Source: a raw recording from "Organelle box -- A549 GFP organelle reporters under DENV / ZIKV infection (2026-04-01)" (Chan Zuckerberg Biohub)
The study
Live A549 human lung adenocarcinoma cells, each well carrying one GFP-tagged organelle marker, were imaged in 3D every 6 h on a spinning-disk confocal, either uninfected or after adding Dengue or Zika virus (two replicate wells per condition for each marker). The collection allows organelles to be compared between infected and uninfected cells.

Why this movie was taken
It is one of 16 uninfected control fields for this marker (wells C1, C2), from well C2; no virus was added. It was not chosen for what it shows and may be uneventful. Left, grey: GFP-tagged EEA1, a marker for early endosomes, as a maximum projection that may not span the whole cell depth; gamma 0.7, fixed contrast, brightest parts can saturate. Right, grey: label-free phase of the same field, one plane. 0.352 µm per pixel. Only 4 frames, at 0, 6, 12 and 18 h after the first; no clock or scale bar is visible in the frames supplied. Cells can move, divide or detach unseen between frames. Bleaching, drift and focus are uncorrected. There is no nuclear or membrane channel. Fields of one well may overlap and are not independent replicates.

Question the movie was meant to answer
What do the EEA1 signal and the cells' number, shape and arrangement look like over 18 h without virus, and does anything change?

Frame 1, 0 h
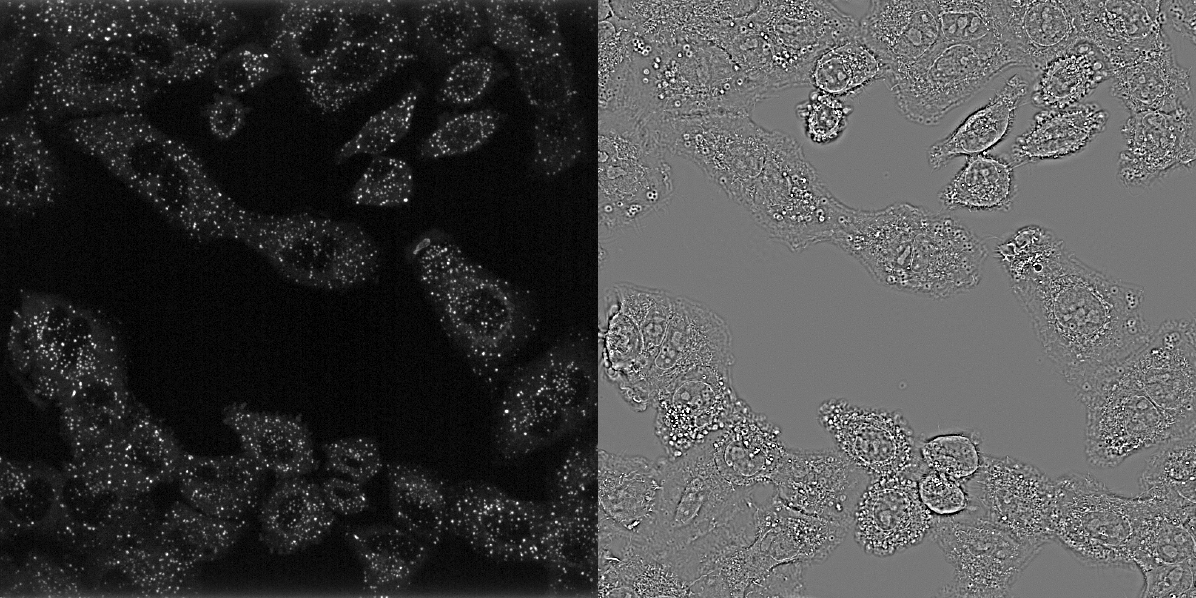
These A549 lung carcinoma cells are running routine endocytosis, keeping many separate early endosomes while they spread and crawl over a partly covered surface. EEA1 is a long coiled-coil tether that binds Rab5 and the lipid PI3P on early endosomes and helps incoming vesicles dock and fuse. From there, cargo is recycled or sent on toward lysosomes. Dengue and Zika viruses are known to enter through endosomes, so these virus-free cells give the baseline against which infected wells can be judged.

Nearly every cell carries dozens of discrete EEA1 puncta through its cytoplasm, over a faint haze that is probably unbound EEA1-GFP. Nuclei appear as dimmer areas; puncta over them probably lie above or below, because the image is a projection. One cell beside the gap has an elongated, EEA1-rimmed structure at its granular, ruffled-looking tip, possibly a large endosome or macropinosome, though a membrane fold could look similar.

Flat cells form islands around an open space, with room to migrate or divide. Several compact cells with strong phase contrast are less spread. The small rounded pair in the lower island is probably finishing division: the two cells are pressed together, and each excludes EEA1 from a narrow bar, about 5 by 2 µm, where its neighbours have round nuclei. The bars lie parallel, about 12 µm apart, as the two chromatin masses do in telophase, although no DNA marker confirms it.

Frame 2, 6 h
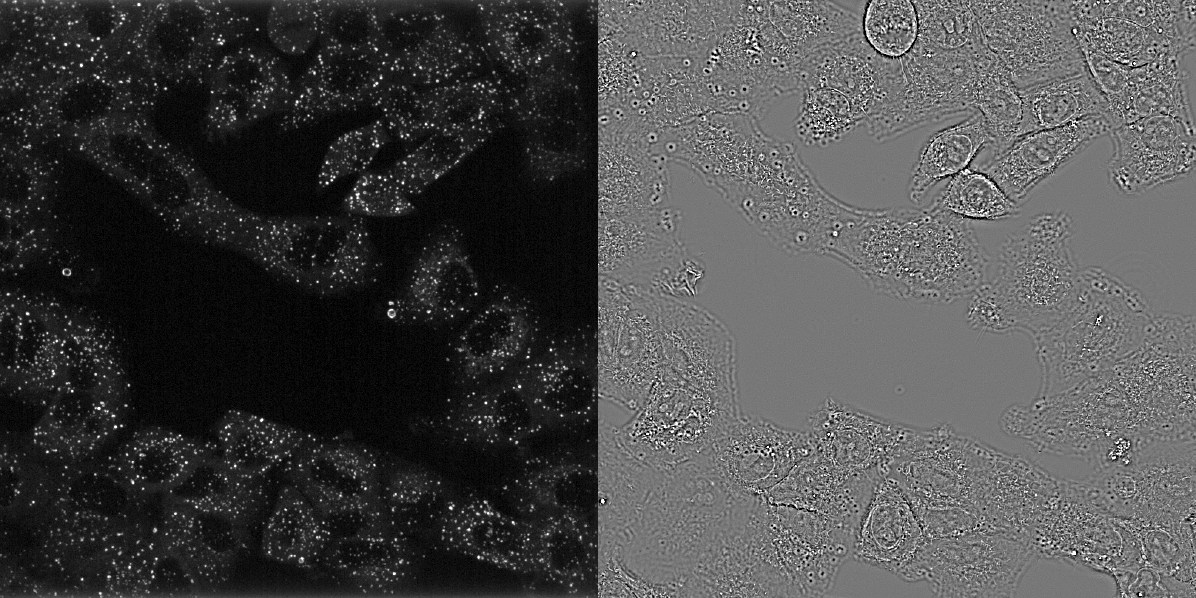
The cells are spreading and closing ranks, while their early endosomes remain numerous and separate. Several compact cells have flattened against their neighbours, including the small rounded pair in the lower island, which can no longer be picked out; daughters re-spreading after division would look like this. The open space has shrunk from about a third of the field to under a quarter.

EEA1 now outlines a hollow ring roughly 2 µm wide at the granular, ruffled tip of a cell beside the gap, and another near a ruffled protrusion on the opposite side. This strengthens the macropinosome reading over a membrane fold: ruffles probably engulf fluid, and the new vacuoles then recruit EEA1.

Where one cell bordered the gap, two now lie side by side; division is plausible, but a neighbour could have moved in. At the upper edge, a smooth, rounded cell is probably in mitosis: EEA1 is excluded from a straight band across its middle, about 8 µm long and 2 to 3 µm thick, as a metaphase plate seen edge-on would do, and no round nucleus shows. Its EEA1 haze is stronger than in almost all other cells and bright puncta are few. Some EEA1 may have left its endosomes, but a taller cell also adds blur and may lie partly outside the projection.

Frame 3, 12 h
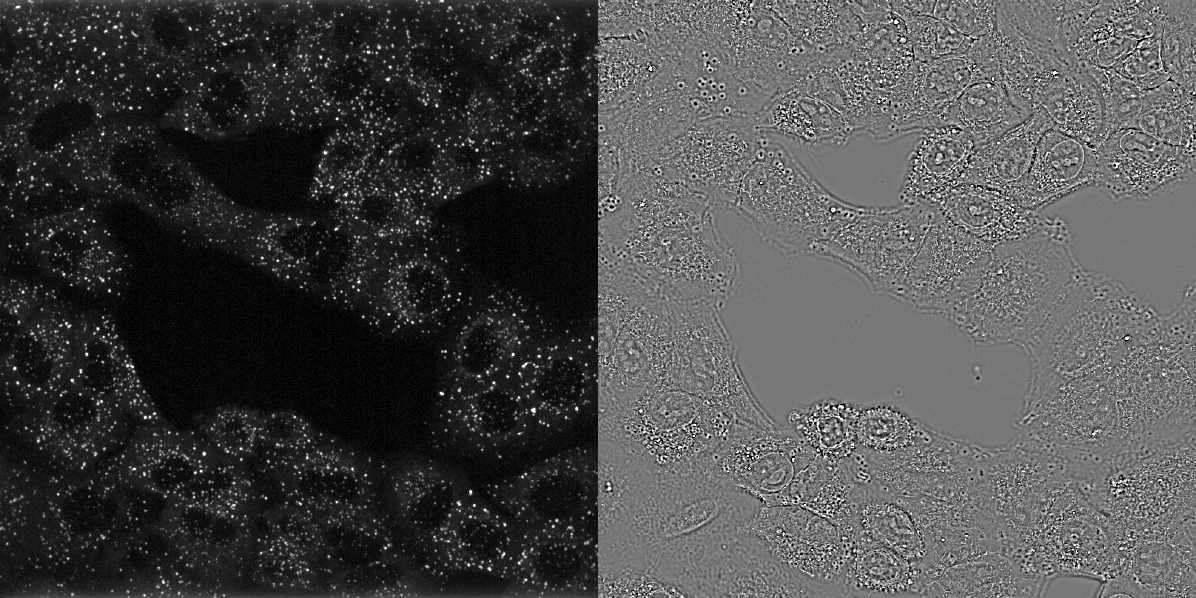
The cells are knitting into a continuous sheet, while early endosome trafficking looks steady. The arm of cells reaching into the gap has joined both the compact trio above and the formerly isolated cell, so their bridge now splits the open space into separate pockets. The remaining free edges curve smoothly inward, suggesting tension, probably from actin bundles spanning neighbouring cells.

The trio has partly flattened, though strong phase outlines show these cells are still thicker than most. Their crowded EEA1 puncta now lie dispersed around clear nuclear shadows. This probably redistributes existing endosomes rather than changing endocytosis.

Both earlier EEA1 rings are gone. How long macropinosomes keep this identity depends on the cell: the PI3P that holds EEA1 is transient on them in macrophages but persists in A431 carcinoma cells (PMC4179697). Maturation, recycling or collapse could each explain the loss. Puncta outline a broken circle, about 5 µm or more across, near the right-hand nuclei; no vacuole shows there in phase, so a chance arrangement is more likely, although phase samples only one plane.

The rounded cell at the upper edge has been replaced by flatter cells, supporting mitosis without proving it. Two compact cells side by side at the gap's lower margin, where one granular cell stood before, may be daughters; both already show round nuclei, so any division ended some time ago.

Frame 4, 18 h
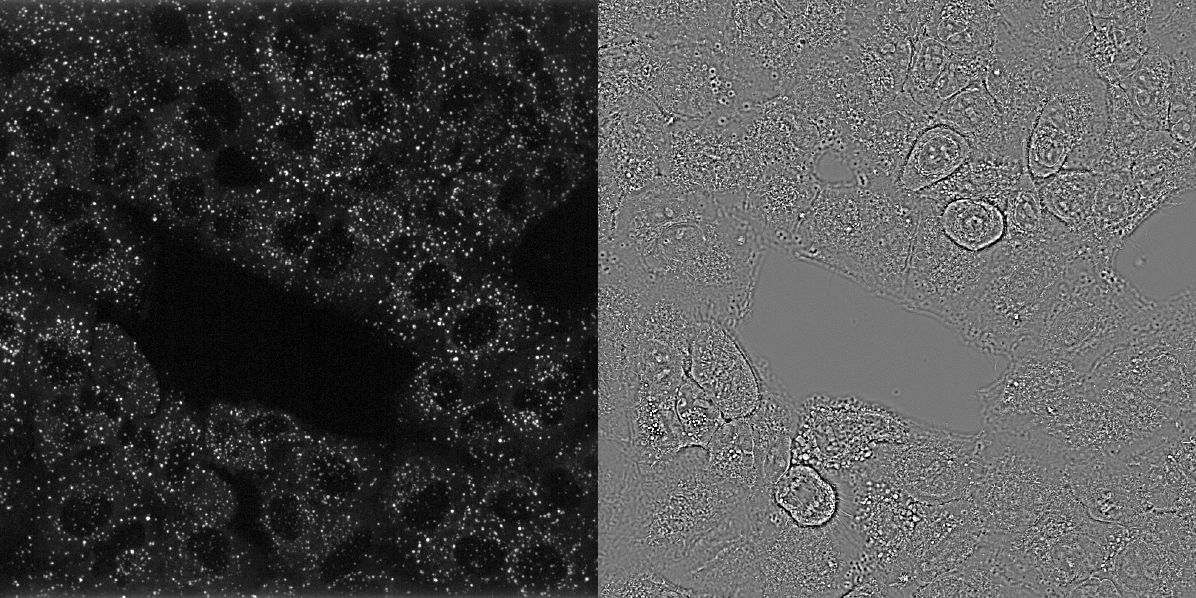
The cells are filling the remaining space and packing into a nearly continuous sheet, with under a tenth of the field still bare. The upper pocket has shrunk from roughly 50 by 30 µm to 15 by 12 µm, losing far more of its area than the other gaps. Yet its edges advanced no faster than those of the right-hand pocket, about 8 µm in 6 h in both, against about 4 µm around the main gap. Small size therefore explains much of its near closure, and actin tension is possible but not needed.

The two compact cells at the gap's lower margin have flattened into a granular mass with two nuclear shadows still side by side, which fits young daughters re-spreading. Just below them, a cell has newly rounded, with fine fibres radiating from its edge and no clear round nucleus, so it is probably entering or in mitosis; its EEA1 haze is strong but its bright puncta are about as dense as elsewhere. Other cells have thickened too. The rounded one in the newly joined region still shows a nucleus and carries densely packed EEA1 puncta, so crowding or approaching mitosis are both possible.

EEA1 endosomes remain separate and scattered, at 6 to 7 puncta per 100 µm² of cell-covered area throughout, with no general clustering or loss. This uninfected baseline is therefore steady endosome organisation in a crowding sheet, though 6 h sampling misses individual fusions.

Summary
Early endosomes receive freshly internalised cargo. EEA1, held there by Rab5 and PI3P, tethers incoming vesicles so they can fuse before cargo is recycled or sent toward lysosomes. In these uninfected A549 cells, EEA1 stayed on many separate puncta throughout, while the cells spread and crowded.

At 0 h, flat islands and several compact cells bordered a large open space, and one rounded pair looked like telophase. By 6 h, many compact cells had flattened, two EEA1 rings about 2 µm wide stood at ruffled cell tips, and a rounded cell at the upper edge showed a band free of EEA1, like a metaphase plate. By 12 h, those rings were gone, the remaining compact trio had partly flattened, and a bridge of joined cells divided the open space. By 18 h, the upper pocket had nearly closed, the main gap had shrunk further, and another cell had rounded near the lower margin. Bare area fell from about 33% to 23%, 15% and 9% of the field. Spreading, migration and probably division all contributed, but six-hour gaps hide their shares.

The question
The movie answers much of it. EEA1 stays on numerous scattered puncta excluded from nuclear shadows, with no general clustering, enlargement or loss. Detected puncta rose slightly, from 6.0 to 7.2 per 100 µm² of cell-covered area, which packing cells closer could explain; their mean width stayed near 0.7 µm, close to the resolution, and mean EEA1 signal in covered areas did not fall. Three other uninfected fields, two from the second well, gave 5.1 to 6.4 puncta per 100 µm² and similarly filled their gaps. Cell arrangement clearly changes: islands at 0 h become a nearly continuous sheet by 18 h. Compact cells flatten, mainly between 0 and 12 h, while some cells round or thicken by 18 h. More nuclear shadows appear later, so cell number in the field probably rises, but without a nuclear marker neither a count nor the role of division versus migration is secure. This account says nothing about infected cells.

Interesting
1. EEA1 rings at ruffled tips (one elongated at 0 h, two round at 6 h) may be young macropinosomes. Moderately sure; folded membrane or other large endosomes could look similar. Add fluorescent 70 kDa dextran, image every few seconds, and test EIPA or PI3-kinase inhibitors.

2. The plate-bearing cell at 6 h has strong EEA1 haze and few bright puncta, but the probable mitotic cell at 18 h has the haze with ordinary puncta, and the telophase-like pair keeps its puncta too. Clathrin-mediated uptake stops in early mitosis and resumes in late anaphase (PMC3924242), so endosomes might change with mitotic stage. Low confidence, because tall cells add blur and may lie partly outside the projection. Label DNA and image full-depth stacks through division.

3. The upper pocket lost almost nine-tenths of its area between 12 and 18 h and the main gap only about a quarter. Its edges moved about 8 µm, like those of the right-hand pocket and twice as far as the main gap's. Size explains much of this; contractile actin may add to it, since in other epithelia concave edges move faster the more they curve (PMC4510701). Uncertain; compare edge speeds at short intervals with an actin marker, with and without myosin inhibition.

